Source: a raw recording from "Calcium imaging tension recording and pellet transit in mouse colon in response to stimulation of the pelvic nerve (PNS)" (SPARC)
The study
The authors excise the whole colon from adult mice, flush it, keep it in oxygenated Krebs-Ringer solution at 35 degrees and stimulate the pelvic nerve to study its effects on colonic motility. The collection combines calcium imaging of interstitial cells of Cajal (ICC), cholinergic neurons and nitrergic neurons with tension recording and pellet transit.

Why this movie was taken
It is one of several ICC recordings, not chosen for what it shows and possibly uneventful. Kit-positive ICC express the calcium sensor GCaMP6f (grey, brighter when calcium rises). Single widefield view of the middle colon; the file name gives 20x and "Mp75", probably a male at postnatal day 75. Stimulation is 20 Hz for 10 s, but its onset is not given. There are 478 frames, each the mean of 5 raw frames, from 0 to about 119 s (about 0.25 s apart, if 0.05 in the file name is seconds per raw frame). Averaging may hide very fast events. Scale is uncertain. One contrast is used throughout, gamma 0.8; movement and bleaching are not corrected, so tissue motion or focus shifts can also change brightness.

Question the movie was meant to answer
Do calcium signals in Kit-positive ICC, or the position of the tissue, change during a recording with pelvic nerve stimulation, and if so when and where?

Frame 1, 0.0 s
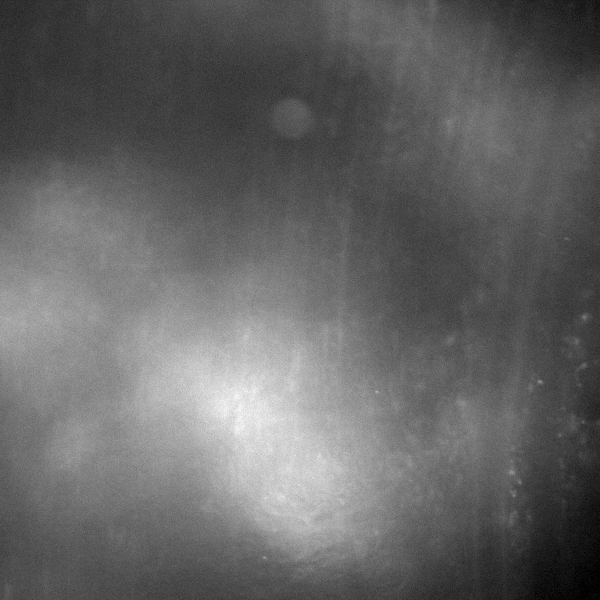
The wall of the middle colon is a coupled system of smooth muscle, enteric neurons and interstitial cells of Cajal (ICC), and here only the Kit-positive ICC carry the calcium sensor GCaMP6f. From other work, colonic ICC form networks around the myenteric plexus and along the submucosal border of the circular muscle, where they act as pacemakers, and lie within the muscle layers [PMC7806270]. Calcium rising in them opens ANO1 chloride channels, and the resulting depolarization spreads through gap junctions to the muscle and makes it more excitable. Acetylcholine from enteric motor neurons generally raises ICC calcium, while nitric oxide suppresses it. The pelvic nerve supplies parasympathetic input to the enteric ganglia, so stimulating it asks whether that command reaches the ICC, and whether the muscle then moves the wall.

At this moment the wall gives uneven, mostly diffuse fluorescence, strongest in one broad patch, where thick tissue, out-of-focus ICC and autofluorescence probably add together. Faint parallel streaks suggest elongated cells aligned with a muscle layer, and finer wavy texture in the bright patch suggests that part of the wall lies nearer focus. Scattered bright points could be ICC parts or autofluorescent cells. A single frame cannot separate high calcium from tissue height or focus, so this is a baseline, with no activity or contraction yet established.

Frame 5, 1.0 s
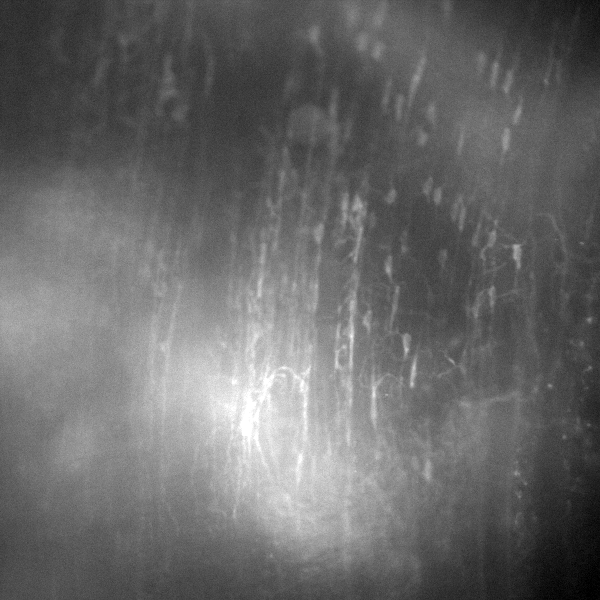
The ICC network switches from quiet to active within about a second, most likely through a calcium rise that recruits cell after cell. A strand near the middle of the field and patches in the upper right brighten first. Spindle-shaped cells and branching processes around and to the right of that strand follow, then the parallel cells and arching processes over the broad bright patch, and last the strands farther left. Recruitment thus runs mainly leftward, across the long axis of the cells. The parallel cells may be intramuscular ICC; the branched ones may be a pacemaker network, at the myenteric plexus or the submucosal border, and the depth of the focal plane is not known.

The diffuse glow and scattered points stay much the same while the cells appear, so a focus shift alone is unlikely. The unresponsive points now look more autofluorescent than ICC. Gap-junction coupling with voltage-dependent calcium entry could recruit cells in this order, as could staggered nerve input. The tissue also slides slightly rightward, suggesting accompanying muscle movement. Without the stimulus onset, spontaneous and nerve-evoked activity cannot be separated.

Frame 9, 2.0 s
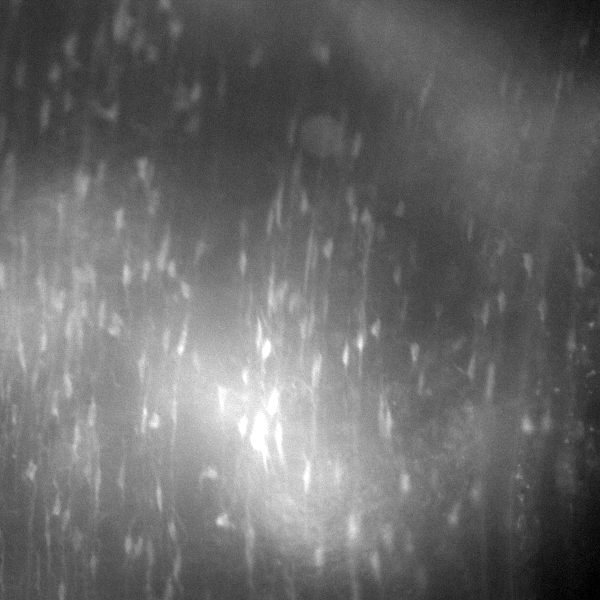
The calcium wave finishes crossing the field while the first cells recruited begin to recover. Fine processes light up in the lower left, and cell bodies then appear throughout the left side by 2.0 s. Meanwhile the upper-right ICC, among the first to respond, fade.

Within cells the signal passes from processes to bodies: strands and arches bright at 1.0 s dim, leaving compact spindle-shaped and triangular bodies. This sequence occurs centrally first and farther left later, so it probably travels with the wave. Thin processes have little volume for their membrane area, so calcium entering by voltage-dependent channels should rise and clear quickly there; bodies probably fill and empty more slowly, perhaps with store release. Defocus could exaggerate the loss of fine processes. Some strands I took for parallel cells were thus probably processes of these cells.

The tissue keeps sliding rightward and now also along the cells' long axis, consistent with contraction here or nearby pulling the wall.

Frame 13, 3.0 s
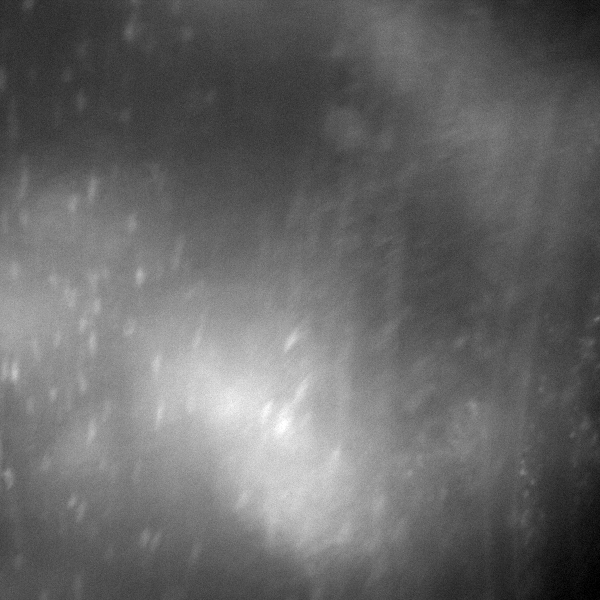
The ICC are recovering from the calcium wave while the wall starts to move faster. By 2.5 s most processes have faded and the bodies are dimming, before the strongest smearing begins, so part of this decline is probably real calcium clearance by pumps into the stores and out of the cell. After that, motion blur and perhaps defocus exaggerate the loss. Many left-hand bodies, recruited last, stay visible at 3.0 s, consistent with recovery following the order of recruitment, although the left is also less blurred.

The central tissue first continues its earlier slide, then reverses along the cells' long axis after about 2.5 s while still moving rightward. Central cells smear into oblique streaks, whereas left-hand cells shift less and stay compact. This uneven displacement means the wall is deforming, not just drifting. Movement accelerating as ICC calcium falls fits the delay between electrical excitation and muscle force, but contraction elsewhere could be pulling this region, and a shared nerve input could drive both ICC and muscle.

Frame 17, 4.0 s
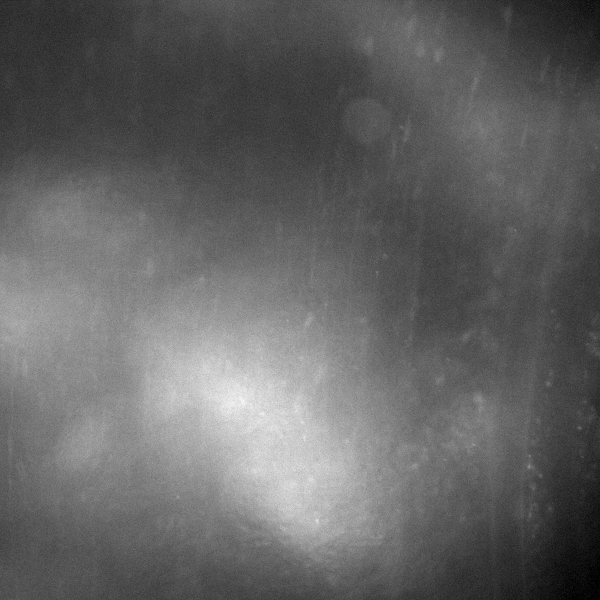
The ICC finish recovering from the first wave while the wall comes nearly to rest in its new position. The left-hand bodies dim in place and have mostly disappeared by about 3.5 s; the central bodies fade more gradually as smearing subsides. Signal loss despite steadier tissue strengthens the case for real calcium clearance, though a focus change could still contribute. The central tissue keeps shifting along the cells' long axis and rightward, slowing until it barely moves between 3.7 and 4.0 s. It does not spring back, so the muscle may be holding tension, here or nearby.

Meanwhile, fine strands in the upper centre and right emerge at 3.2 to 3.5 s and then weaken, while spindle-shaped bodies appear in the far upper right and persist to 4.0 s. This repeats the earlier process-to-body order and suggests a second, more restricted ICC activation near where the first began. Reduced blur or wall tilt could also reveal these cells, so renewed firing remains provisional.

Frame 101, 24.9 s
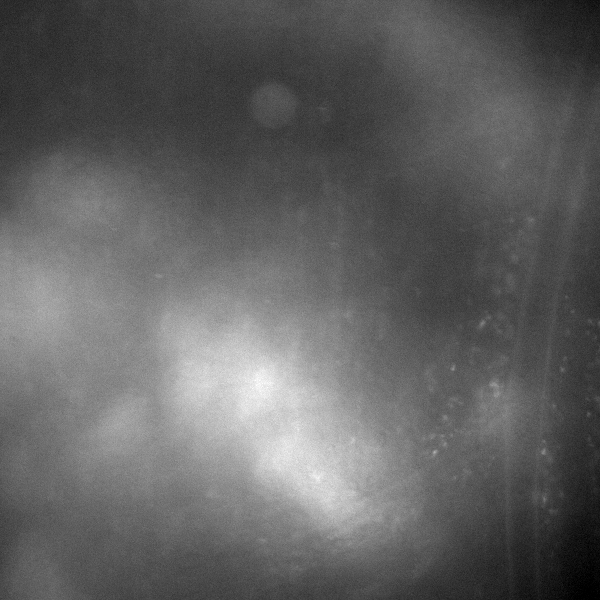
The ICC network fires as a rhythm, so the first wave was not a one-off: further waves recruit the field at about 6, 10.5, 14, 18 and 22 s, one every 4 s or so. The regular interval favours a pacemaker network with its own period, although nerve input could start or tune it.

The direction changes while the period holds. The wave at 6 s begins on the left and runs rightward, opposite to the first. Over the next waves the gradient turns, until at 21.5 to 23 s recruitment runs mainly along the cells' long axis: faint strands appear along the upper wall, fine processes flare there by about 21.7 to 22.0 s, bodies then dominate, and lower and right-hand cells join last. The last bodies fade around 23.9 s and the field is quiet at 24.9 s. The leading site therefore probably moves between cycles. Some loss of process detail may be defocus, as the bodies look soft.

The wall slides sharply leftward during the wave at about 10 s, so any tension held at 4.0 s relaxed or was overcome by muscle pulling elsewhere. At 22 s it barely moves until the cells are lit, then slides rightward, and muscle strands at the right edge bend as calcium falls. This repeated order supports ICC excitation preceding contraction, though shared nerve drive remains possible.

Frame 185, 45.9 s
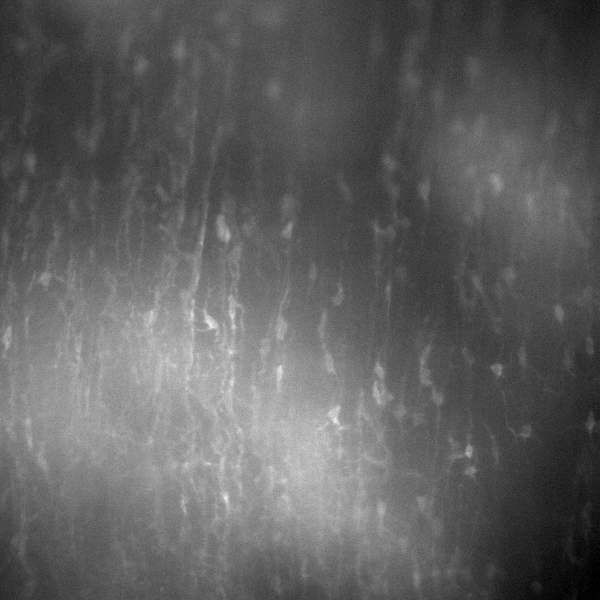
The wall makes its largest movement so far while the ICC network keeps firing about every 4 s. After waves at about 26 and 29.5 s, the wall jerks leftward from 30.7 s. Between about 32 and 38 s it sweeps rightward by roughly two-thirds of a field and along the cells' long axis by nearly half a field, bringing other cells into view. It stays displaced at 45.9 s, so muscle here or nearby is probably holding tension. In five other recordings with this protocol, movement is also modest for the first 30 s and several times larger in the next 30 s. Stimulation was therefore probably given near 30 s, and this sweep is probably a nerve-evoked contraction.

As the sweep begins, ICC processes across the upper and central field light almost together at 32.4 to 32.7 s, about 1 s earlier than the rhythm predicts. Nerve input or stretch may have advanced this wave, but smearing then hides the cells until about 37 s.

The rhythm is clear again from about 38 s. Nearly the same strands, beside the same triangular cell, light up at 41.9 s and again at 45.9 s, with signal passing to bodies and clearing in between. Right-hand cells rekindle before those farther left, so waves now run mainly leftward. The period is about the same as before the sweep, which favours a coupled pacemaker. It also matches the roughly 15 cycles per minute of submucosal ICC in mouse colon [PMC7806270]. From 40 s the wall only creeps, so an ICC wave need not bring large local movement.

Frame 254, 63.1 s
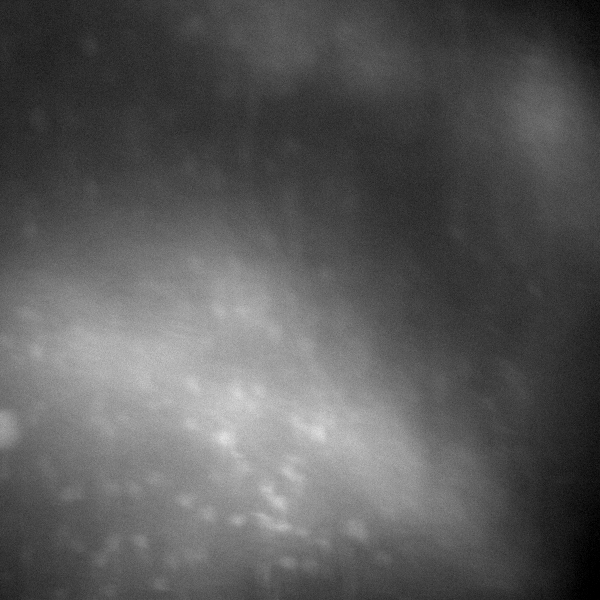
The ICC network keeps its rhythm of about 4 s: waves recur at about 50, 53 and 57 s, the last bodies of one fade at 59.1 s, and those of the next fade at 63.1 s. The same interval ran before the wall's large sweep and has now continued for about 25 s after it. A single 10 s nerve train could not directly drive all these cycles, which favours an intrinsic pacemaker that nerve input might still modulate.

This wave again travels leftward. Processes of branched cells light along the right edge from 59.6 s, central and left-hand processes follow by 61.1 s, and bright bodies dominate from 61.6 s while the right-hand cells fade. The starting site may therefore lie outside the field.

The displaced wall holds its position, with small rocking, until it begins shifting back along the cells' long axis by about 60.6 s, before the left-hand ICC light up. This may be the held contraction starting to relax, or muscle near the earlier-recruited cells pulling the rest. By 63.1 s strong smearing, perhaps with defocus, exaggerates the calcium decline. Movement is larger than around 45.9 s, so wave-to-contraction coupling, or wall tension, probably varies.

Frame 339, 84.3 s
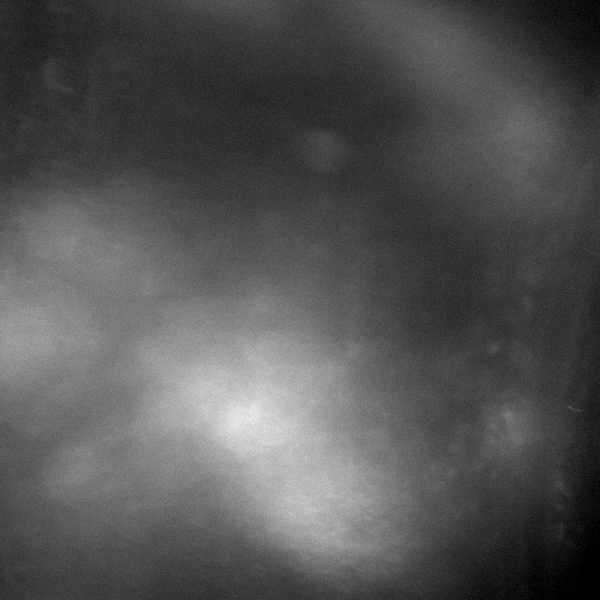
The ICC rhythm holds near 4 s while the direction of its waves reverses and the wall returns. At 64 to 66 s a wave still runs leftward. At about 68 s one starts in the middle of the field and spreads both ways. From about 71 s waves run rightward, starting progressively farther left. Meanwhile the wall slides back leftward and along the cells' long axis, and by about 82 s the clustered cells and arch seen early in the recording are again in view. The starting point moves farther across the field than the tissue does, so the leading site probably migrates within the network as well, perhaps as tension or nerve input changes which cells recover first.

In the wave at 80.3 s, processes light along the left side and their bodies dominate by 80.8 to 81.3 s. Central cells follow by 81.8 s, and right-hand processes and bodies flare at 82.8 s before fading by about 84 s. Some far-right cells appear by 82.3 s, before nearer ones are fully lit, suggesting a second route or starting site. Left-hand bodies vanish as right-hand cells ignite, which favours local calcium clearance over a whole-field focus change. Crossing takes about 2.5 s, slower than the 1.5 s at around 60 s. By 84.3 s late blurring would hide a faint onset on the left, where the next cycle is due.

The wall only creeps rightward during this recruitment, then shifts back leftward by 84.3 s, so coupling to movement stays variable.

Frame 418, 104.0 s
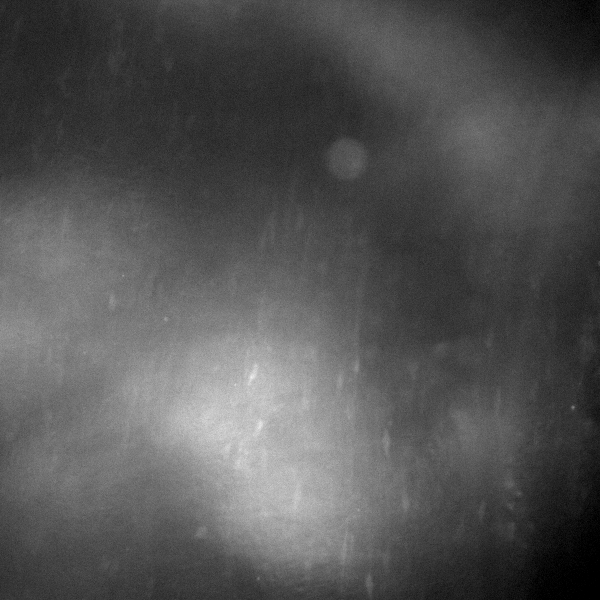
The ICC network goes on firing about every 4 s without a lapse: left-hand cells light at about 85, 89, 93, 97.6 and 101.6 s, and the same central and right-hand bodies that are fading at 100.0 s fade at 104.0 s, with near-silence between. All five waves begin on the left and run rightward, so the leading site may have settled there for now. In the last one, processes light on the left at 101.5 s, central ones at 102.0 s and most right-hand bodies by 102.5 s.

Crossing shortens cycle by cycle, from about 2.5 s to about 1 s. Cells may be better coupled or more fully recovered. But right-edge strands light before nearer cells in the last two waves, so a second front entering from the right, or a front turning toward the cells' long axis, would shorten the apparent crossing too.

Left-hand bodies fade first, while a bright central cluster outlasts its processes. Bodies remain fairly sharp as they dim, strengthening the case for calcium clearance.

The wall jerks leftward during the wave at about 94 s, yet in the last wave central tissue only creeps along the cells' long axis before, during and after recruitment, more than the right edge does. Movement therefore is not clearly triggered by each wave, and muscle tone or contraction elsewhere may drive it.

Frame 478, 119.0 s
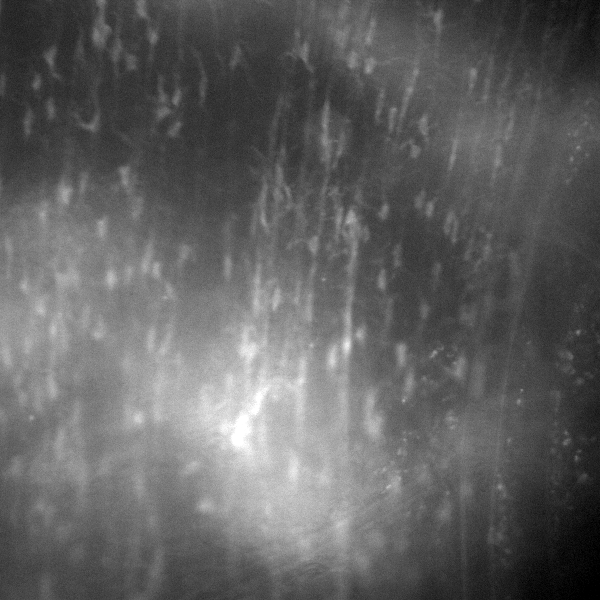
The ICC network is still pacing about every 4 s as the recording ends, but its direction changes again. At about 106 s nearly the whole field lights within half a second, with a slight delay along the cells' long axis. At 109.7 to 110.2 s right-hand cells lead. At 112.3 s processes at the right edge fire well ahead of the rest, and excitation reaches the centre and left only at about 113.4 to 114.3 s. The new wave starts in the upper left at 118.0 s, spreads down the left side and into central processes by 118.5 s, and reaches upper-right bodies by 119.0 s. The leading site has therefore not settled; at least two regions, one beyond the right edge and one toward the upper left, probably compete to start each cycle.

In the cycle around 115 s the upper-right cells fire twice, at about 113 s and again near 116 s as the central cells dim. A second front returning from the left would explain this, and it shows these cells can recover within about 3 s.

The tissue rocks leftward until about 117.0 s, then rightward before the first visible cells light, so ICC in this field cannot have triggered that return; muscle relaxation or activity elsewhere might. The persistent rhythm suggests an intrinsic pacemaker that nerve input could still modulate.

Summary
The colon's Kit-positive ICC act as a coupled network that fires as travelling calcium waves, about 30 of them, one every 4.0 s on average, before, during and after the largest wall movement. Coupling through gap junctions and force from the muscle are known from other work and not measured here. In each wave processes tend to light first, bodies then dominate, and the signal clears. The period matches the roughly 15 cycles per minute of pacemaker ICC at the submucosal border of mouse colon [PMC7806270], though the imaged layer is not identified.

Direction changes repeatedly. The first wave ran leftward, the wave at 6 s rightward, and the wave at 22 s along the cells' long axis. Waves ran mainly leftward at 42 to 66 s, began mid-field at 68 s, ran rightward at 71 to 102 s, came from the right at 110 to 114 s and from the left at 118 s.

The wall swept by roughly two-thirds of a field across and nearly half a field along the cells' axis at about 32 to 38 s, stayed displaced until about 60 s, and was mostly back by 80 s. Smaller movements followed some waves and preceded others.

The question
Partly answered. ICC calcium changes repeatedly across the field: cells are nearly silent at 0.0 and 24.9 s, left-hand bodies are lit at 3.0 s, and the network is active again at 119.0 s. Tissue position changes most at 32 to 38 s. The stimulus time is not marked, but five other recordings with this protocol also move far more between 30 and 60 s than in their first 30 s. Stimulation was therefore probably given near 30 s, and the sweep is probably the response. At its start, ICC lit almost together at about 32.5 s, roughly 1 s early; otherwise no lasting change in ICC rate stands out. Smearing hides the cells from about 34 to 37 s, so a brief excitation or inhibition there could be missed. Without a stimulus timestamp or an unstimulated control, a spontaneous contraction is not excluded.

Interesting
1. Wave direction changes many times while the period stays near 4 s. The reversal between the first and second waves happened with the wall nearly in the same place, so the changing view cannot explain it all. Competing pacemaker sites are likely, and varying activation sequences at a steady frequency are known for submucosal ICC [PMC7806270]. Confidence is fairly high for the direction changes and moderate for the cause. Wider-field imaging with motion correction, with and without tetrodotoxin, would test this.

2. Processes appear before bodies and fade sooner. Calcium may enter processes quickly through voltage-dependent channels, while bodies add store release. Confidence is moderate for the order, since any lag is near the 0.25 s sampling limit, and low for the mechanism, since defocus also hides processes. Faster confocal imaging with T-type or L-type channel blockers, or with store depletion, would separate them.

3. The wall's sustained displacement from about 32 to 60 s outlasts many ICC cycles and a 10 s stimulus, and its return brings the same cells back into view, so it is not simple drift. A nerve-evoked contraction that rides over a largely unchanged ICC rhythm would fit. Confidence is moderate. Simultaneous tension recording, stimulus timestamps, and atropine or nitric oxide synthase inhibition would test it.

